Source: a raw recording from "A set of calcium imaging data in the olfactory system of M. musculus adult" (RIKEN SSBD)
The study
In vivo two-photon GCaMP imaging of sensory neurons, their axon terminals in glomeruli, and mitral/tufted cells in adult mice, comparing activity during nasal airflow (natural breathing, artificial sniffing or continuous flow) and during odors at several dilutions.

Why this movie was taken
It is one recording of that collection, apparently a cinnamaldehyde trial (1:1000, inferred from the file name) in a tracheotomized mouse under artificial sniffing (one cycle per 0.6 s, inferred). GCaMP3 reports calcium in mitral/tufted cells, inferred to be dendrites in glomeruli. Both panels show the same 509 x 509 µm field, 1.99 µm per pixel. Left: lightly smoothed gray fluorescence. Right: dF/F against the mean of 48-53 s, 4 µm blur, detector offset not subtracted (black no change; red +30%, yellow +80%, white +150% or more; blue -25%, cyan -50%). 88 frames, 0.429 s apart, 3-frame running mean, 39.9-77.3 s of an 81 s recording. Odor onset is not recorded; about 55 s is inferred from other trials; offset is unknown. No motion or bleaching correction; sniffs are not resolved and fast flicker or banding may be aliasing.

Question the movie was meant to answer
Does fluorescence change around the presumed odor time and, if so, where, in which direction and for how long?

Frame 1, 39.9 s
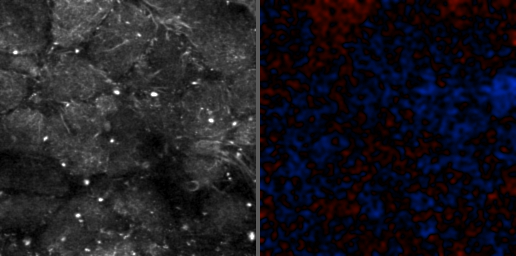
The system is the glomerular layer of a living mouse olfactory bulb. GCaMP3 here probably labels the dendrites of mitral and tufted cells, which fill rounded compartments roughly 100 µm across, separated by darker gaps, with fine processes streaking through or between some of them. From other work, each glomerulus collects axons of sensory neurons expressing one odorant receptor. Those axons release glutamate onto the tufts, while local interneurons hold the excitation in check, so an odor can raise calcium in some glomeruli and lower it in others. Sensory neurons can also respond to airflow itself, so the artificial sniffs may already drive this network. The experiment asks what cinnamaldehyde adds to that drive.

About 15 s before the inferred odor time, the tufts appear to be near their resting state. dF/F is mostly fine-grained noise with no strongly activated glomerulus. One glomerulus-sized patch is modestly below the later reference level, and a few neighbouring areas elsewhere are slightly above it; these could reflect ongoing activity or slow drift or movement. Basal fluorescence differs between glomeruli, but this could reflect GCaMP expression or depth as much as calcium. The small, very bright spots cannot be identified from this frame; their brightness alone does not indicate firing.

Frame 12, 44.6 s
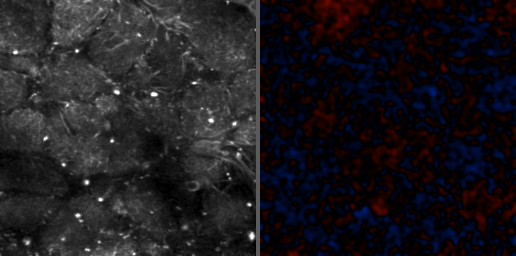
Before the inferred odor time, the mitral and tufted tufts seem to idle rather than rest. Weak calcium rises, only about 5-10% when averaged over a glomerulus-sized area, come and go over one to a few seconds. Around 41-44 s several central glomeruli brighten, at one point following the outline of a single glomerulus and at others spreading diffusely across neighbours. By 44.6 s most have faded, while a streaked glomerulus toward the field's upper edge is again slightly raised, as it was at 39.9 s. My earlier "near their resting state" is better read as a fluctuating baseline.

Airflow-driven sensory input, shared between glomeruli through local circuits, could produce such fluctuations, as could spontaneous bursts within the tufts. However, 0.6 s sniffs sampled every 0.43 s can alias into a slower flicker, so neither their timing nor their apparent spread can be trusted. The low patch at the field's edge has mostly recovered, so it does not indicate lasting inhibition. An odor response must outlast or exceed this flicker.

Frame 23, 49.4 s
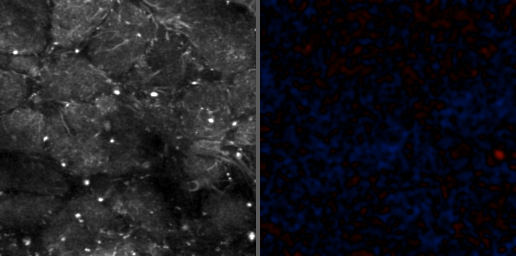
The mitral and tufted tufts keep fluctuating without odor, and no glomerulus sustains a rise. Calcium signal lifts weakly across several central glomeruli at 45.5 s, largely fades by 46.3 s, then lifts again over a broader area at 46.8 s before subsiding. By 49.4 s the same region is slightly below reference. The lifts cross glomerular borders, which would fit shared airflow drive or coupling through local circuits, but out-of-focus neuropil, small movements or aliased sniffs could also blur them together.

The dip probably reflects the low phase of this fluctuation rather than odor-evoked inhibition. The field also looks quieter partly because 48-53 s defines the reference, which pulls dF/F toward zero.

One compact bright spot beside the fibre-like processes goes from below reference at 45.5 and 47.6 s to clearly above it at 49.4 s. It could be a brief calcium rise in a small process or cell, or a bright structure shifting in the focal plane; it is too isolated to count as a glomerular response.

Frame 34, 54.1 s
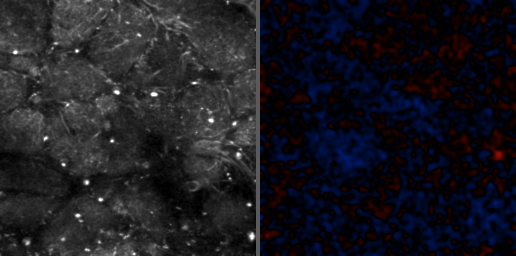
The mitral and tufted tufts are still fluctuating, with no sustained rise as the inferred odor time approaches. Some changes now follow single glomeruli: a streaked one near the upper edge is slightly low at 50.2 s, raised at 52.4 s and low again at 53.2 s. At 53.2 s a small part of a lower tuft and a glomerulus at the left edge brighten, then largely fade by 54.1 s. Such independent timing would fit separate receptor inputs or bursts among mitral/tufted cells sharing a glomerulus, so baseline activity is probably not only a shared airflow drive, although aliased sniffs could still contribute.

At 54.1 s a left-central glomerulus sits modestly below reference. It could be briefly inhibited or between bursts, but one weak dip of uncertain timing is not an odor response.

The compact spot beside the fibre-like processes falls below reference at 52.4 s and rises again at 54.1 s. Its recurrence fits either repeated calcium events or movement through the focal plane.

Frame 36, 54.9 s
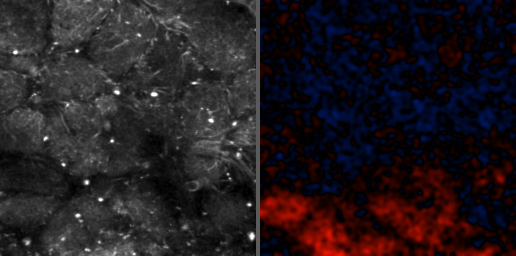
Cinnamaldehyde has probably begun to drive mitral and tufted tufts, close to the inferred odor time. At 54.5 s the lower field is still at baseline. By 54.9 s GCaMP3 fluorescence is up by roughly 15% in the two lower-left glomeruli and about 7% in their larger neighbour, more strongly and coherently than in the earlier fluctuations. Glutamate from odor-activated sensory axons would depolarize the tufts and admit calcium, although a large spontaneous burst is not yet excluded.

The rise is uneven: a lower-right glomerulus stays near or below reference, which fits different receptor inputs. Small bright spots in one responding tuft barely change, arguing against a uniform brightness jump. However, if the frame was scanned top to bottom, an onset partway through would appear only below, so the quiet upper glomeruli may not be unresponsive. The three-frame mean also blurs onset and size.

The left-central dip largely faded by 54.5 s, so it was not lasting inhibition.

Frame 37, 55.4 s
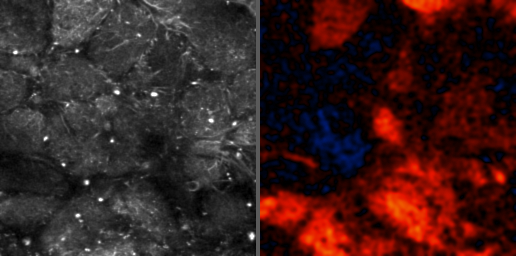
Cinnamaldehyde is probably now driving a selective pattern of glomeruli. Within one frame, GCaMP3 fluorescence in the responding lower mitral/tufted tufts climbs to roughly 25-30%, about 40% in their brightest parts, and tufts that were quiet at 54.9 s join them. These include a glomerulus at the upper edge that rises to about 35%, the streaked one beside it more weakly at 15%, and a small central one that lights up almost alone. Several follow glomerular outlines, as expected if each receives axons of one receptor type, while a lower-right glomerulus and much of the upper-left field stay near reference. The late appearance of the upper responders supports a scan-order cause for their earlier silence, so it need not mean slower activation.

The left-central glomerulus is modestly below reference while its neighbours rise. Interneurons driven by active glomeruli may be inhibiting its tufts, but much of the central field was already low at 54.9 s and this glomerulus dipped before the odor, so persistence must decide.

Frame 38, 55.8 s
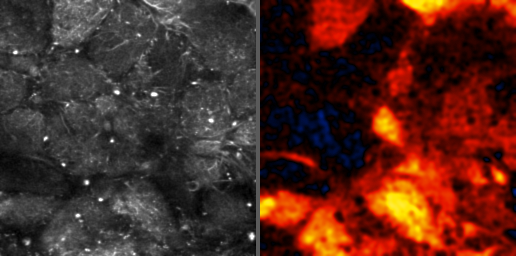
The mitral and tufted tufts selected by cinnamaldehyde are driven harder, with little change in which glomeruli lead. GCaMP3 fluorescence climbs to roughly 80-90% in the strongest lower tuft and at the upper edge, nearly as high in the small central glomerulus, and less in the streaked one. This exceeds every earlier fluctuation, making a spontaneous burst unlikely. The three-frame mean would turn an abrupt step into such a ramp, so real onset may be faster.

The strongest tuft peaks in one part, so its dendrites may receive unequal input or share this compartment with a neighbour. A thin process bordering the lower-left dark area now brightens along more of its length, probably a dendrite carrying calcium from spiking cells.

The lower-right glomerulus now rises weakly, so I would call it weakly responsive, unless neighbouring light spills in. The left-central dip persists but becomes fainter and patchier, leaving inhibition unproven.

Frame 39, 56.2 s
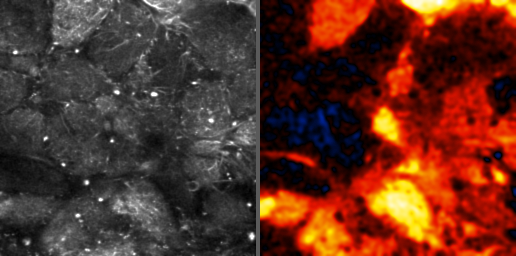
Cinnamaldehyde continues to drive the selected mitral and tufted tufts, but not equally. GCaMP3 fluorescence passes roughly 100% in the strongest lower tuft and at the upper edge, while the two lower-left tufts gain little and may be nearing a plateau. A three-frame mean spreads one step over only three frames, so the strongest lower tuft's further rise suggests that calcium is still building, probably from continued glutamate input across sniffs, with the indicator's own slow rise contributing. The upper responders started a frame later, so smoothing could still explain theirs.

Weaker inputs now become distinct: the mid-right glomerulus brightens as a bounded block of roughly 25-30%, and the small one above the central responder rises along with its narrow extension. Bright spots within the mid-right glomerulus barely change, so focus drift is an unlikely cause.

The left-central dip persists beside this growing excitation, slightly favouring inhibition. A small area bordering the mid-right glomerulus also dips, though for too short a time to interpret.

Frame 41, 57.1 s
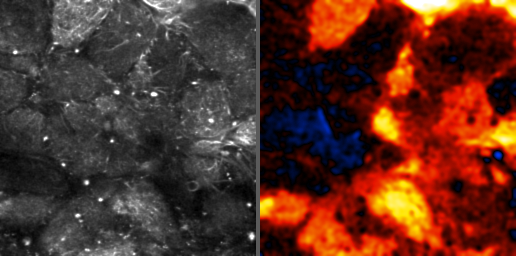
Cinnamaldehyde now drives the mitral and tufted tufts with different time courses. The strongest lower tuft stops rising and eases from about 90% to 75%, the two lower-left tufts weaken, and the lower-right glomerulus halves to about 10%. Meanwhile the upper-edge tuft climbs further, to about 140%, and the streaked, mid-right and small upper-central glomeruli climb too. A tuft at the right edge, among fibre-like processes, doubles from about 40% to 75%, probably a late-recruited input. Adaptation of sensory input or growing local inhibition could explain the declines, but lower tufts fall while upper ones rise, so scan order and aliased sniffs may contribute.

The left-central dip deepens over both frames into a coherent area about 4% below reference. Having been low for most of 2 s, it now favours odor-linked inhibition, probably by interneurons driven from active neighbours, although lost ongoing input could do the same.

The thin lower-left process fades to near reference, so its calcium rise was brief. The compact spot beside the fibres drops while neighbouring structures brighten, with the tissue hardly moving, so these may be separate fine processes with opposite calcium changes.

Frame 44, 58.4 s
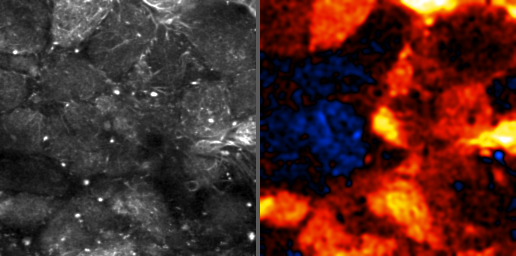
Cinnamaldehyde is still driving these mitral and tufted tufts, but the response is narrowing. The strongest lower tuft eases steadily, from about 90% to 65% in its most active part, and the mid-right and small upper-central glomeruli now decline too. Because the fall is no longer confined to the lower field, it is less likely to be a scan-order effect; sensory adaptation or growing interneuron inhibition is more likely. The lower-right glomerulus returns nearly to reference, and the haze between lower tufts thins, as expected if it was partly neighbouring light.

The decline is not general: the small central and upper-edge tufts stay high, while the right-edge tuft climbs to about 100%, suggesting slower or more sustained input. The compact spot beside it stays low.

The left-central dip widens into a rounded, glomerulus-like area and deepens to about 7% below reference. After about 3 s it looks like sustained odor-linked suppression, either active inhibition or loss of ongoing input. Its sharpest decreases lie along one thin process and a small spot, which could reflect slight movement instead.

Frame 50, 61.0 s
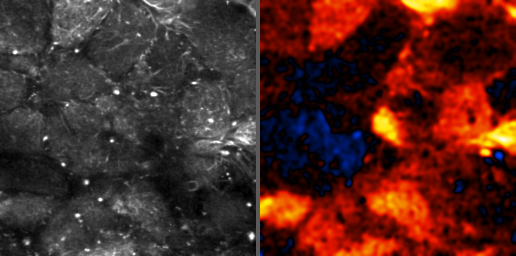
Cinnamaldehyde's drive on the mitral and tufted tufts now settles into a slowly declining plateau that differs between glomeruli. The small central tuft holds around 65-80%, while the strongest lower tuft slides to roughly 50% in its most active part and the upper-edge and right-edge tufts also ease from their peaks to just over 80%. Sensory adaptation or local inhibition would fit this uneven decline, but an unrecorded odor offset cannot be excluded.

The mid-right glomerulus dims around 59.2-59.7 s, then recovers by 61.0 s to at least its earlier level, so its previous fall was not steady adaptation. This swing is slower than the roughly 1.5 s flicker that 0.6 s sniffs would alias into, so its input probably waxes and wanes.

The left-central suppression persists, about 6 s after it began, although it retreats from its upper right border and the shallower dip above it thins. Excitation in neighbours has not erased it, supporting sustained inhibition or lost ongoing input. Beside the right-edge tuft, one compact spot has brightened by about two thirds while its neighbour stays dim. Both keep their positions, so they are better read as two small structures, perhaps processes or cell bodies, with opposite calcium changes than as displaced tissue.

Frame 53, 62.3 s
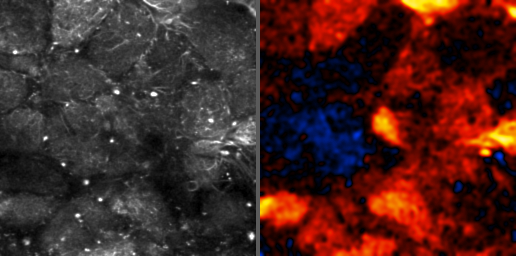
The mitral and tufted tufts still hold a sustained cinnamaldehyde response, but its late plateau is weakening. The small central tuft, until now the steadiest, slips from about 75% to 55%, mostly in the last frame. The mid-right and streaked glomeruli also dim then and the right-edge tuft loses about a fifth of its signal, while the strongest lower tuft and the upper-edge tuft change little. GCaMP3 typically decays within about a second once activity stops, so these slow, partial losses suggest continuing input weakened by adaptation or inhibition rather than a finished response. The mid-right glomerulus has dimmed and recovered before, so its fall may again be temporary.

The left-central suppression now lasts over 7 s. It becomes shallower and patchier in its core while regaining its upper right border, and the weak dip above it thickens again, so its earlier retreat was fluctuation rather than recovery. Aliased sniffs could produce these late shifts, although a weak rise just below the mid-right glomerulus argues against a uniform brightness drop.

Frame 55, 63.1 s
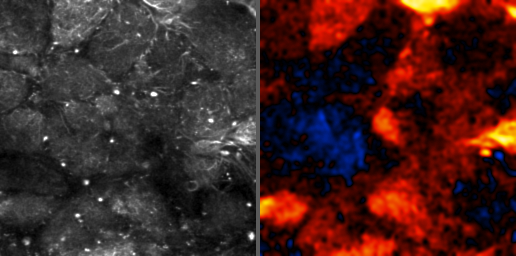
The mitral and tufted tufts are losing cinnamaldehyde drive unevenly. GCaMP3 fluorescence in the small central tuft falls steadily from about 55% to just under 40%, the strongest lower tuft eases slightly, and the mid-right glomerulus fades to roughly 12%, blending into its surroundings. The right-edge tuft barely changes, the upper-edge tuft recovers from about 80% to over 90%, and the small upper-central glomerulus holds or strengthens in part. An odor offset should lower all of them, so adaptation or inhibition specific to each glomerulus is more likely, unless some inputs simply outlast the odor. The weak rise below the mid-right glomerulus has also faded, so it no longer argues against a shared dimming, but the steady tufts do.

The left-central suppression, now past 8 s, becomes slightly deeper and more coherent along its inner border while the adjacent central tuft weakens. Inhibition driven only by that neighbour should ease, so broader interneuron input or lost ongoing drive fits better. The lower-right glomerulus slips patchily below reference, too briefly to call inhibited.

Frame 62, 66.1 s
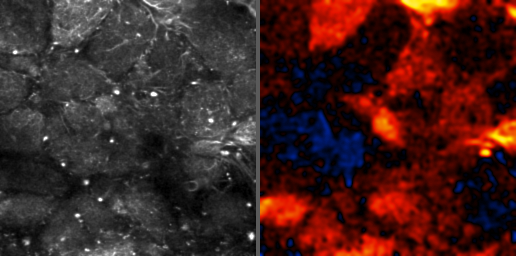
The mitral and tufted tufts still carry a sustained response, but cinnamaldehyde drive appears to be shifting between them. GCaMP3 fluorescence in the small central tuft bottoms near 35% at 64 s, recovers to about 45% by 65 s and holds, while the lower tuft that led at onset falls to 20-25%. These opposite trends weaken a single shared decline. The partial recovery also corrects my reading at 63.1 s: that tuft's loss was not one-way adaptation, so renewed sensory input or relief from local inhibition is more likely. An aliased sniff rhythm remains possible.

From about 63.5 s, a rounded compartment roughly 30 µm across, between the central tuft and the suppressed area, rises gradually to about 25% and stays up. Its outline is visible in the basal fluorescence, so it is probably a late-recruited small glomerulus rather than shifted tissue.

The left-central suppression, now past 11 s, fluctuates in depth without following the central tuft, again favouring broader inhibition or lost ongoing drive. The upper-edge tuft remains high at about 75%, while the right-edge tuft has eased to about 50%, roughly half its peak.

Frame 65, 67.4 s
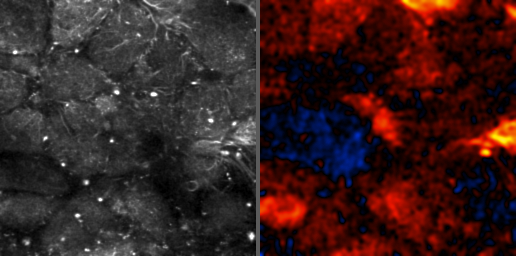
Cinnamaldehyde's drive is now weakening across many mitral and tufted tufts together, a broader decline than the earlier uneven losses. GCaMP3 fluorescence in the streaked glomerulus falls from about 28% to 15% and in the small upper-central one from roughly 21% to 10%. The small central tuft holds until 67.0 s, then drops from about 42% to 29%, and the upper-edge tuft, high until now, slides from 77% to 53%. The mid-right and lower tufts also fade. Odor offset could produce this, as could broad adaptation or a low sniff-aliased phase. Only the right-edge tuft remains near its earlier level of about 50%, so any offset would have to leave that input active longer.

The compartment beside the central tuft stays at 20-25% as the tuft dims, which makes it more likely a separately driven glomerulus.

The left-central suppression, now past 12 s, fills in and deepens along its inner side while excitation around it wanes. Inhibition tied to these neighbours should ease, so lost ongoing drive or slowly decaying inhibition fits better. The shallow dip above it thickens, then thins, so it remains fluctuation.

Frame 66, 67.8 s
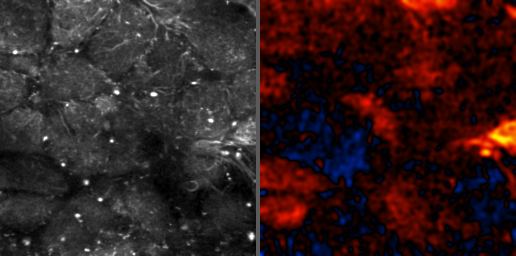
The mitral and tufted tufts continue to lose cinnamaldehyde drive. In one frame GCaMP3 fluorescence in the small central tuft drops from about 29% to 17%, the lower tuft that led at onset from 17% to 10%, and the lower-left tuft from 27% to 15%. The upper-edge tuft falls steeply too, from about 53% to 33%, while the right-edge tuft holds near 50%. So many tufts falling together points to odor offset with one longer-lasting input, although broad adaptation is not excluded.

Against this trend, the dim area above the lower-left tuft rises to roughly 13% within a sharp border. The tissue does not shift at this moment, so its cells are probably firing as the odor ends. In other work some neurons around glomeruli respond to odor offset itself [PMC3578271], and release from inhibition could do the same here.

The left-central suppression lifts in its outer part but stays coherent beside the central tuft, so any recovery is only partial. The lower-right glomerulus is patchy around reference and shows no clear inhibition.

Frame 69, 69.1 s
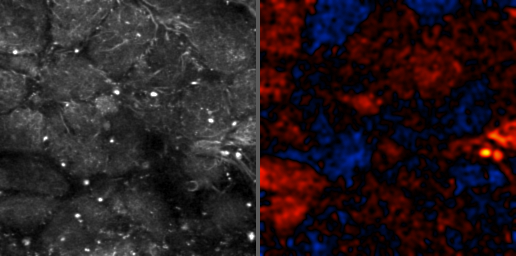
Cinnamaldehyde drive on the mitral and tufted tufts now largely collapses, making odor offset more likely than adaptation alone. GCaMP3 fluorescence in the upper-edge tuft falls from about 33% to near reference by 68.3 s, then below it, and the small central tuft reaches reference by 68.7 s. The streaked glomerulus goes from excited to about 7% below reference, and the mid-right one dips slightly. These undershoots could reflect lingering inhibition or reduced ongoing input.

The right-edge tuft holds at about 50% until 68.3 s, then falls to about 25%: its input or calcium outlasts the others but is ending too. Beside it the compact spot that was dim during the odor now brightens in place, so an opposite calcium change there fits better than displacement. The small compartment beside the central tuft stays near 18% after that tuft has emptied, confirming that the two are driven separately.

The dim lower-left area rises further, to about 16%, and weak rises appear in glomeruli along the left edge, an excitation that comes as odor drive ends. The left-central area now splits: its outer left part recovers and overshoots to about 6% above reference, fitting release from odor-linked suppression, while its inner part stays 7-9% below.

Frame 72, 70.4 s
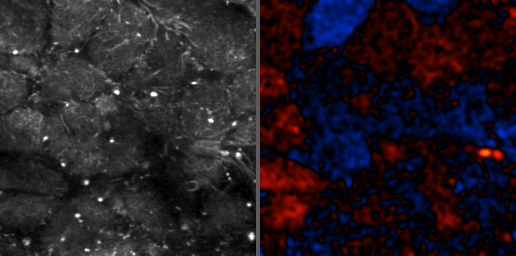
The mitral and tufted tufts have lost nearly all cinnamaldehyde-evoked excitation, and several now sit below their pre-odor level. GCaMP3 fluorescence in the right-edge tuft, the last strong responder, shrinks to a strip by 69.6 s and falls below reference by 70.4 s, and the small compartment beside the central tuft fades from about 18% to 7%. With even the longest-lasting inputs gone, odor offset is the likeliest cause.

The streaked glomerulus deepens steadily to about 12% below reference, filling its outline while its left neighbour stays slightly raised. It was clearly excited during the odor, so its undershoot follows its own activity; lingering interneuron inhibition, weakened airflow drive or a tired sensory input would fit. The mid-right dip spreads into a shallow band joining the inner left-central area, which stays low, whereas the outer left-central part remains about 8% above reference.

The dim lower-left area remains raised at about 13%, so some cells stay active after the odor-driven ones fall silent. The paired spots beside the right-edge tuft fade only slowly and without moving, so their calcium probably has its own time course.

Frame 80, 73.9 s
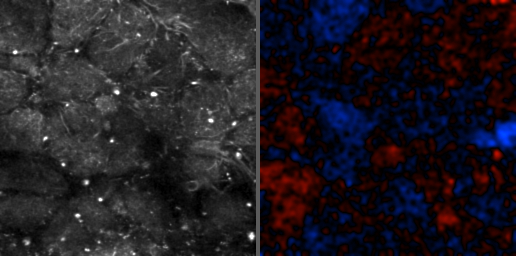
The mitral and tufted tufts now settle at different levels after the odor. The right-edge tuft, the last strong responder, undershoots furthest: it averages nearly 20% below reference by 71.7-72.1 s, more in its core, and then eases only slightly. A post-odor loss of airflow-driven sensory input, lingering interneuron inhibition, or hyperpolarization after strong firing could all keep its calcium low. One of the compact spots beside it decays to reference between 70.9 and 71.7 s while the other stays raised, again independently and in place.

A new suppression appears: a patch at the upper border of the left-central area, near reference at 70.0 s, falls to about 11% below by 71.3 s and stays there. Before the odor this patch was among the more active, so it may be losing ongoing drive. Elsewhere recovery is under way: the streaked glomerulus climbs partway back, and the mid-right dip stays distinct until 72.6 s, then thins.

The dim lower-left area declines slowly, from about 13% to 9%. This gradual decay after a sharp rise at odor offset looks more like prolonged post-odor firing than drift.

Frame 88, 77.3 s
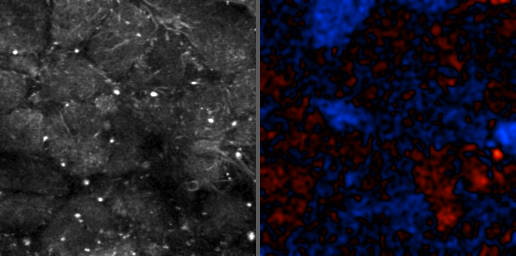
The mitral and tufted tufts show no new odor-sized excitation, but several still have not returned to baseline. The right-edge tuft stays about 16% below reference, about 7 s after its excitation ended. That seems long for hyperpolarization after firing, so reduced sensory input or lingering inhibition fits better. The spot beside it brightens again.

The patch at the upper border of the left-central area deepens to about 15% below reference around 75-76 s and is still low at 77.3 s, while the tissue beneath it returns near reference. This patch has been low for about 6 s, beginning after the odor response ended, so it is a late change rather than the odor-time suppression carried on. Lost ongoing drive or slow inhibition could cause it, and slow signal loss may contribute because this site was already declining before the odor.

The streaked glomerulus stays about 8-13% below reference, so it has not recovered. The dim lower-left area falls to about 5%, close to its pre-odor level, as expected for a prolonged but ending post-odor response. Tissue among the lower-right fibres is weakly raised by 77.3 s, too late to interpret.

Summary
The movie shows glomeruli in which mitral/tufted dendrites receive odorant-receptor-specific sensory input, shaped by interneurons in ways known from other work. From 39.9 to 54.5 s, their GCaMP3 signal fluctuated weakly, by about 10% or less over a glomerulus. Between 54.5 and 54.9 s several lower tufts rose together; upper-edge and small central tufts followed by 55.4 s, an order that scanning could explain. The strongest passed 100% by 56.2 s.

Time courses then diverged. The leading lower tuft peaked early and declined, the small central tuft waned and partly recovered, a small compartment beside it rose only after about 63.5 s, and the right-edge tuft peaked late, near 58 s. A left-central area sat about 5% below reference.

Most tufts lost half of their remaining signal by about 67.9 s and the right-edge tuft by 69.2 s, probably after odor offset. As they fell, a dim lower-left area rose to about 16% and then decayed slowly, and the outer left-central part rebounded above reference. The streaked upper-left and right-edge tufts undershot by about 12% and 19%.

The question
The movie answers most of it. Fluorescence clearly changes near the presumed odor time: increases begin at about 15% at 54.9 s, reach about 30% to over 100%, follow glomerular outlines by 55.4 s and end by about 70 s, after roughly 12-14 s. Decreases occupy the left-central area during the odor. After it, the streaked and right-edge tufts fall below reference, as does, from about 71 s, a patch at the upper border of the left-central area. A third pattern, excitation at offset, appears in the dim lower-left area.

Two other cinnamaldehyde trials of the same field show nearly the same odor map, offset timing, lower-left rise and undershoots, so these are not chance events or tissue shifts; sideways drift in this trial is about half a micrometre. Cinnamaldehyde as the cause, response latency and offset still lack an odor trace or blank trial. Smoothing and aliasing limit exact times, and the undershoots are small enough for slow signal loss to contribute.

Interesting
1. The right-edge tuft peaks late and falls more than a second after the others, in all three trials. Its input may differ in odor sensitivity, adaptation or inhibition. I am confident of the timing difference, not of its cause. Imaging sensory terminals and mitral/tufted dendrites together, faster and across dilutions, would separate these.

2. The outer left-central area is suppressed during the odor and rebounds at offset, while the dim lower-left area is excited at offset. Release from inhibition could do both; cells near glomeruli that respond to odor offset are known [PMC3578271]. I am confident of both events, which recur, but not of the mechanism; the inner left-central part was already drifting down before odor. Varied odor duration, trials with and without airflow, and local GABA-receptor block would test it.

3. The streaked and right-edge tufts go from excited to below reference and are still low at 77.3 s. Reduced airflow-driven input, known to support basal activity in glomeruli [PMC13116878], or lingering inhibition could explain this. I am fairly sure for the right-edge tuft, less for the streaked one, which was slowly declining before odor. Longer recordings with sensory-terminal imaging would test it.

